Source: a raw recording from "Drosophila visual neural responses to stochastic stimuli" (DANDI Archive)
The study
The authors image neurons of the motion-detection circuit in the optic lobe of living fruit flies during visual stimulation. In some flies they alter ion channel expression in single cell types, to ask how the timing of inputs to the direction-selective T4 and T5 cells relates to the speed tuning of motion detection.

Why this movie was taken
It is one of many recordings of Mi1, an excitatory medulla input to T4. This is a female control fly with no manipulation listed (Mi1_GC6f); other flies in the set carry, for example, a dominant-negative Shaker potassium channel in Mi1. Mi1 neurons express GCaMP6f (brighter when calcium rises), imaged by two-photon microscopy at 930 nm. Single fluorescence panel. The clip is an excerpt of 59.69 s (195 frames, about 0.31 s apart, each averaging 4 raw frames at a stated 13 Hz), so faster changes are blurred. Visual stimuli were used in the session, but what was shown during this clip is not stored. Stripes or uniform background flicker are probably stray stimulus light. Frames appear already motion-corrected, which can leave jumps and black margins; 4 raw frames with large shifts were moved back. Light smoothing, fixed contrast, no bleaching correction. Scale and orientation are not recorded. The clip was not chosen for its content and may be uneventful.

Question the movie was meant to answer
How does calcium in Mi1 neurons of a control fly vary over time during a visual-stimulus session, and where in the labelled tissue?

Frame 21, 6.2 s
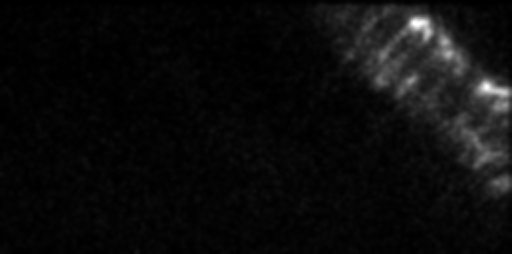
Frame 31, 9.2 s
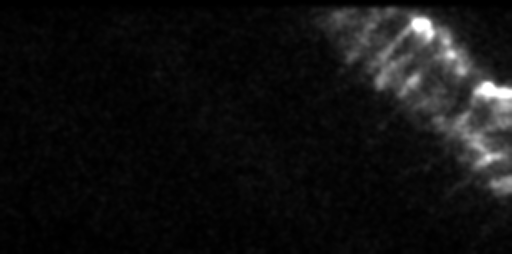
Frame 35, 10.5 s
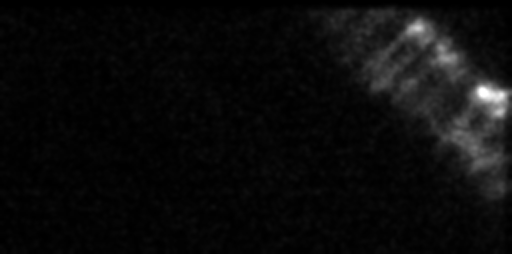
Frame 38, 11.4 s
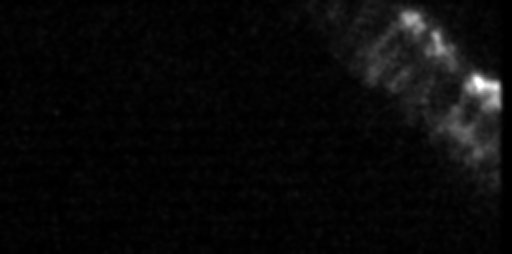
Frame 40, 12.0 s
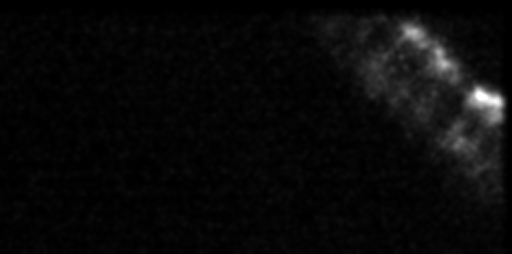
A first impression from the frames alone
The brain itself appears to shift with the 10 s stimulus cycle. Judged by eye on the contact sheets, the dark margin at the cut edge is narrow or absent in many stimulus-bout frames (6.2-10.2, 15.7-18.8, 27.1, 28.9 s). It is wider in many quiet-period frames (11.4-13.5, 22.2-23.7, 30.5-33.8, 50.8-54.5 s), and the top margin is also wide at 15.1 and 32.3 s. The trend persists as the tissue drifts but is weaker in the later bouts. My notes treated the movement as sporadic. If it is locked to the stimulus, the fly may be responding behaviourally (leg, proboscis, head or retinal-muscle movement), and a stimulus-locked depth change could add to the Mi1 cycle. A change of behavioural state could also alter Mi1 gain. The exceptions help: at 43.1 s the margin almost vanishes under steady light and the end and middle columns brighten, whereas at 3.4 s the tissue is similarly placed but dim. Position alone therefore does not set the signal. Registration biased by the brighter pattern during bouts is the main alternative.

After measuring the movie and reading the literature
Motion correction, not the brain, moves each cycle
In this one fly recording the picture shifts about every 10 seconds in step with the nerve-cell signal, but the tissue stays almost still against the edges of the original camera field, so the shift was added by the motion correction and is not the brain moving sideways.

What cannot be tested comes first. The uncorrected frames, registration code, stimulus record, behaviour video and a calcium-insensitive channel are missing, so raw position is inferred from the margin edge, in one movie with six cycles.

The first reader saw the dark margins narrow while Mi1 neurons were bright and widen while they were dim, and suggested that the fly moves its brain with each cycle. The margins do behave so: 10 s amplitudes are 2.6 and 3.2 displayed px, and mean margins are smaller in the nominal bout half in 6 of 6 cycles. Locking is to the Mi1 cycle; the stimulus is not recorded.

A margin shows only how far software moved the picture. If the tissue had moved first, a correct shift leaves neurons fixed while the margin changes. Tracking columnar texture after local contrast normalisation shows the opposite: neurons ride with the margin, slope 0.89 in y (n 185) and -0.92 in x (n 132), with the same result from background-only edges and in bright and dim frames. Over all 190 trackable frames the 10 s movement drops from 2.94 to 0.27 px in x and from 2.96 to 0.29 px in y when measured from the field edge, while an added 1 px movement is recovered as 1.02 and 0.80 px.

Some results go against a perfectly still brain. One of four residual tests reaches p 0.048 (y, 0.36 px), and frames with no right margin sit 0.7 px apart from the rest. There is real slow drift. So true movement below about 0.65 px stays open, as does movement in depth.

The large effect repeats in 0 of 4 usable other movies. Smaller false correction does occur: y in rec_15982371, partly y in rec_15983144, and sub-pixel jitter in rec_15982381, whose slow drift is nevertheless corrected properly.

The cause is untested. The shift follows brightness (r 0.65), but its link to the intensity centroid does not beat its null, and simple registration reproduces the shifts only at r 0.43 or less. Averaging 4 frames can blur a shift but not create a 10 s one; the 4 raw frames moved back by the preparers, of 780, are too few. The excerpt limits the count to six cycles. The earlier motion correction is the processing step that produced the effect.

The calcium cycle survives realignment (0.35 against 0.31 as stored); traces from 11 regions correlate at a median 0.95 with the originals, with error about 0.4 SD.

The source paper could not be opened. The nearest paper opened, PatchWarp, already recommends brightness-invariant registration; what remains is a quality-control note on one file.

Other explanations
1. Behaviour (leg, proboscis, head, retinal muscle) shifts the brain in the plane. FOR: locked to the 10 s Mi1 cycle; visually driven retinal movements exist (PMC10103069). AGAINST: position against the field edge moves 0.27 and 0.29 px against 2.9-3.0 px stored, with mixed sign across 6 cycles. As cause of the visible shift: about 2%. A residue up to about 0.65 px cannot be excluded.
2. Depth movement locked to the cycle. FOR: quiet frames look softer. AGAINST: sharpness barely follows brightness (r -0.19), and averaging 4 differently mis-shifted raw frames also softens. Untestable in one plane; about 5% as an added component.
3. The tracker is fooled by brightness. AGAINST: injected shifts recovered to 0.09-0.17 px in bright and dim frames, an injected 10 s movement recovered, slopes agree in bright and dim halves, raw, log and normalised images agree apart from a few outlier frames.
4. Margin edges misread. AGAINST: background-only edges agree. FOR: frames with zero right margin sit 0.7 px left of the rest against the field edge (-0.47 vs 0.22), a small edge bias or clipping.
5. Stray light drives registration. r 0.23, inside the null (-0.37 to 0.33). Not favoured, not excluded.
6. The shift makes the Mi1 10 s cycle. AGAINST: relative 10 s amplitude 0.31 stored, 0.35 realigned.

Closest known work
Nearest: PMC9142688 (PatchWarp), opened, passages read. Same: two-photon calcium movies rigidly registered to a template; notes that its ECC measure is invariant to brightness and contrast and, with local intensity normalisation, may register better than cross- or phase correlation. Differs: the passages report no false shift locked to activity. What is left as new is only a quality-control note on this one file.
- PMC8371135, opened, passages. Same: fly optic-lobe imaging registered by cross-correlation or RASL. Differs: no such error mentioned in those passages.
- PMC12214772 (CRASH2p), opened, passages. Same concern with motion in GCaMP data; registers on a calcium-insensitive red channel. Differs: real motion, larvae.
- PMC10103069, opened, passages. Real visually driven retinal movements, the suggested cause. Differs: retina, not medulla; not needed here.
- PMC13211874, opened, passages. Mi1 calcium; those passages say nothing on this.

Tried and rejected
- First margin threshold used columns with tissue; replaced by background-only edges, same answer.
- Reproducing the shifts with plain or phase correlation and four templates: best r 0.43 in y, 0.41 perpendicular; algorithm fault unidentified.
- Intensity centroid as sole cause: does not beat its circular-shift null.
- Blur as sign of depth change: r -0.19, too weak.
- rec_15982381 as a clean negative control: only its slow drift is corrected properly; its fast jitter is not. Its margins correlate with brightness after detrending (-0.49, -0.48), but without a 10 s component (p 0.39, 0.77).
- First cycle means against the field edge hinted at a bout shift up to 1.2 px; removing drift made the signs mixed.
- rec_15982265 left out; one script crashed on a flat margin and was rerun.

